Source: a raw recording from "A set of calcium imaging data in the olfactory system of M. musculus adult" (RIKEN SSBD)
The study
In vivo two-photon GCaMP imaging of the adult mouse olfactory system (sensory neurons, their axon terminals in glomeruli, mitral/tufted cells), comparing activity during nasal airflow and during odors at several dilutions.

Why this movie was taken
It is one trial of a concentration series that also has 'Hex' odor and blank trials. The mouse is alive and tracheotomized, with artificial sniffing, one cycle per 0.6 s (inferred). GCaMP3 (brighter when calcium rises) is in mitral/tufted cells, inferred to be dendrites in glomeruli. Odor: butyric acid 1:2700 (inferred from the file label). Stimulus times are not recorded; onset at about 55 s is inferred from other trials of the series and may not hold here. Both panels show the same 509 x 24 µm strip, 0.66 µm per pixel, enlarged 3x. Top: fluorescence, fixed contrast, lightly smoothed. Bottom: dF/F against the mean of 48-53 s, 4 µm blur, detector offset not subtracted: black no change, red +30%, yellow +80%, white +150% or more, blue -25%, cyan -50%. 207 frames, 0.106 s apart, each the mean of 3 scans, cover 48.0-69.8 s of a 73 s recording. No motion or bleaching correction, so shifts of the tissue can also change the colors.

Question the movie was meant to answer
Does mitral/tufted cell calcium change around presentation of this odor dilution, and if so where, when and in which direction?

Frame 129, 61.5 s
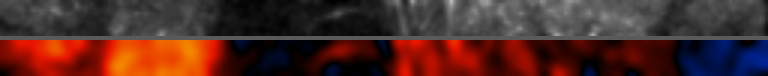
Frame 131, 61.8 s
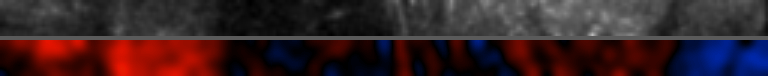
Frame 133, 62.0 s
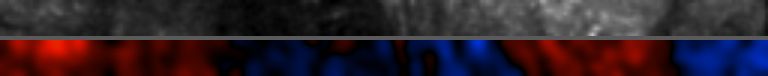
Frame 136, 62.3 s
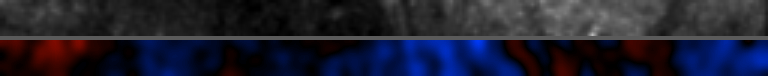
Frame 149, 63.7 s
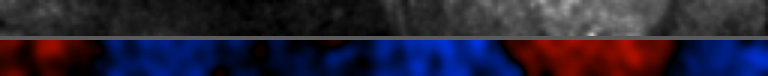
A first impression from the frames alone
Tufts unresponsive at odor onset switch on as the odor response fails. Seen: this block shows no onset response at 55.2-55.4 s, then rises from baseline at 61.1 s to about 23% at 61.5 s, with a patch near 40%. Raw fluorescence rises too, and the block ends sharply at its neighbour. It rises while that neighbour falls, so spillover is unlikely. The patch stays near 28% at 62.0 s after the surrounding tufts have eased, so the response is not uniform within the block. The earlier notes report the same timing with 'Hex' odor and only a weak rise without odor. Known: offset-activated bulb output has been described [PMC13066794]. Inference: release from lateral inhibition, an off-responding receptor input, or a pressure change when the valve switches. The weak rise without odor keeps the valve explanation open.

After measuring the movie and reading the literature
A glomerulus lights up when odor ends
One smell-processing unit in a mouse's olfactory bulb does not respond when butyric acid arrives but brightens for about two sniffs when the odor appears to end; it does so after a second odor too, but a smaller rise at the same moment without odor means a change in airflow may cause part or most of it.

What decides this case came out partly against the first reader: the trial without odor shows the event too. Odor duration and valve flow, which would settle the cause, are not recorded.

Mitral and tufted cells carry smell signals out of the olfactory bulb, and their dendrites gather in glomeruli. Here butyric acid excites several glomeruli from 55.2 s. The left-edge block, probably one glomerulus cut by the frame, stays at baseline. At 61.2 s it rises, peaking at 0.22 and, one sniff later, 0.16. The step is larger than any pre-odor window in five movies. It is seen in the gray panel too, and the tissue shift, which dates from odor onset, is too small to make it. Averaging three scans per frame cannot create it.

Two details change. The patch mostly follows resting brightness, with a patch-to-rest gain of 2.0-2.5 in 5 of 5 movies, so it is probably denser neuropil; a small slower residue in this movie is not excluded. The rise also starts while the adjacent glomerulus is still strongly active, which argues against release from that neighbour; it coincides with the first weak sniff of a more distant one.

The rise occurs at 61.0-61.3 s in 5 of 5 movies. By dF/F it exceeds the blank in 3 of 4 odor trials (0.125, 0.103, 0.152 against 0.053); Hex 1:900 (0.058) equals the blank. In absolute brightness only 2 of 4 are clearly larger, and butyric acid, the trial in question, is 1.4 times the blank. The blank also steps at 55.2 s, so this glomerulus seems to respond to switching itself.

An odor component is still supported. Two Hex trials are two to three times the blank by either measure. Another glomerulus steps up at offset in 3 of 3 Hex trials but not after butyric acid. This shows odor-dependent off responses in the field, not their presence in the left block. I put an odor-related off response plus a smaller flow response at 0.45, flow switching as main cause at 0.4, and low or residual odor at 0.1. The cellular mechanism is untested.

M/T glomerular off responses are published; the nearest paper I opened is PMC13066794, and PMC3578271 proves off responses in juxtaglomerular cells by varying odor duration. What is left is the single-sniff timing under artificial sniffing, in one mouse with one trial per condition. The probable source paper could not be opened. The observation stands in part; its neural interpretation cannot be decided from these data.

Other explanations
1. Flow/pressure change at valve switching, about 0.4 as main cause of the left-block event. For: blank steps 0.070 at 55.2 s and 0.053 at 61.2 s, outside all other blank windows; same time in every trial. Against: 2-3 times larger in two Hex trials; no clear onset step in 4 of 4 odor trials (0.013-0.041), though odor could mask it. A flow response enlarged after odor would blend this with the best reading.
2. Low or residual odor in the line, about 0.1. For: the butyric-driven glomerulus is somewhat active late in the blank (0.06 at 59-61 s; stripes 58.5-64 s) and after Hex 1:300 and 1:900. Against: no sustained block response during dilute Hex 1:900.
3. Release from the adjacent glomerulus, about 0.03: the block rises before it collapses, and it is barely active during Hex. Release from unseen glomeruli is open: in Hex 1:900 and 1:100 the block is slightly low early (-0.04, -0.02) and then ramps to 0.03-0.07 before offset.
4. Receptor-level off input: needs axon-terminal imaging; part of the best reading.
5. Motion, focus, spillover: below 0.03 for the peak.

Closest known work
Nearest: PMC13066794 (passages read): two-photon imaging of M/T glomeruli in Thy1-GCaMP6f mice; distinct subpopulations respond to onset and offset, with anticorrelated ON and OFF patterns that persist after the odor. Same: offset-activated M/T glomeruli. Differs: other odors and indicator, odor timing checked by PID; here tracheotomized with artificial sniffing and a brief two-sniff event. Left as new: at most the timing in single sniffs under pump-controlled sniffing. 
PMC3578271 (passages read): juxtaglomerular off responses, proven by varying odor duration. Same: offset-locked calcium rise. Differs: cell class, and that test is missing here. 
PMC3610170 (passages read): warns that sniff bursts can mimic offset responses in M/T glomeruli. Differs: steady artificial sniffing here. 
PMC8127944 (keyword passages read): onset and offset dynamics excluded from its analysis. 
PMC11908152 (searched for offset/rebound, no match). 
Cited in PMC13066794, not opened: Patterson, Lagier & Carleton 2013; Inagaki et al. 2020.

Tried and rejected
My first draft called the blank bump 'not clearly above noise'; a sliding step test showed it is above every other time in that movie, so the claim was narrowed. Separate patch: mostly explained by brightness and common gain in five movies. Tissue shift: dates from 55-57 s and is too small. Saturation and repeated frames: none relevant. Release from adjacent glomerulus: timing wrong. Dose dependence: none in single trials. Irregular sniffing: pre-odor period 0.59-0.60 s in all five trials. Locating the source paper: four searches failed.

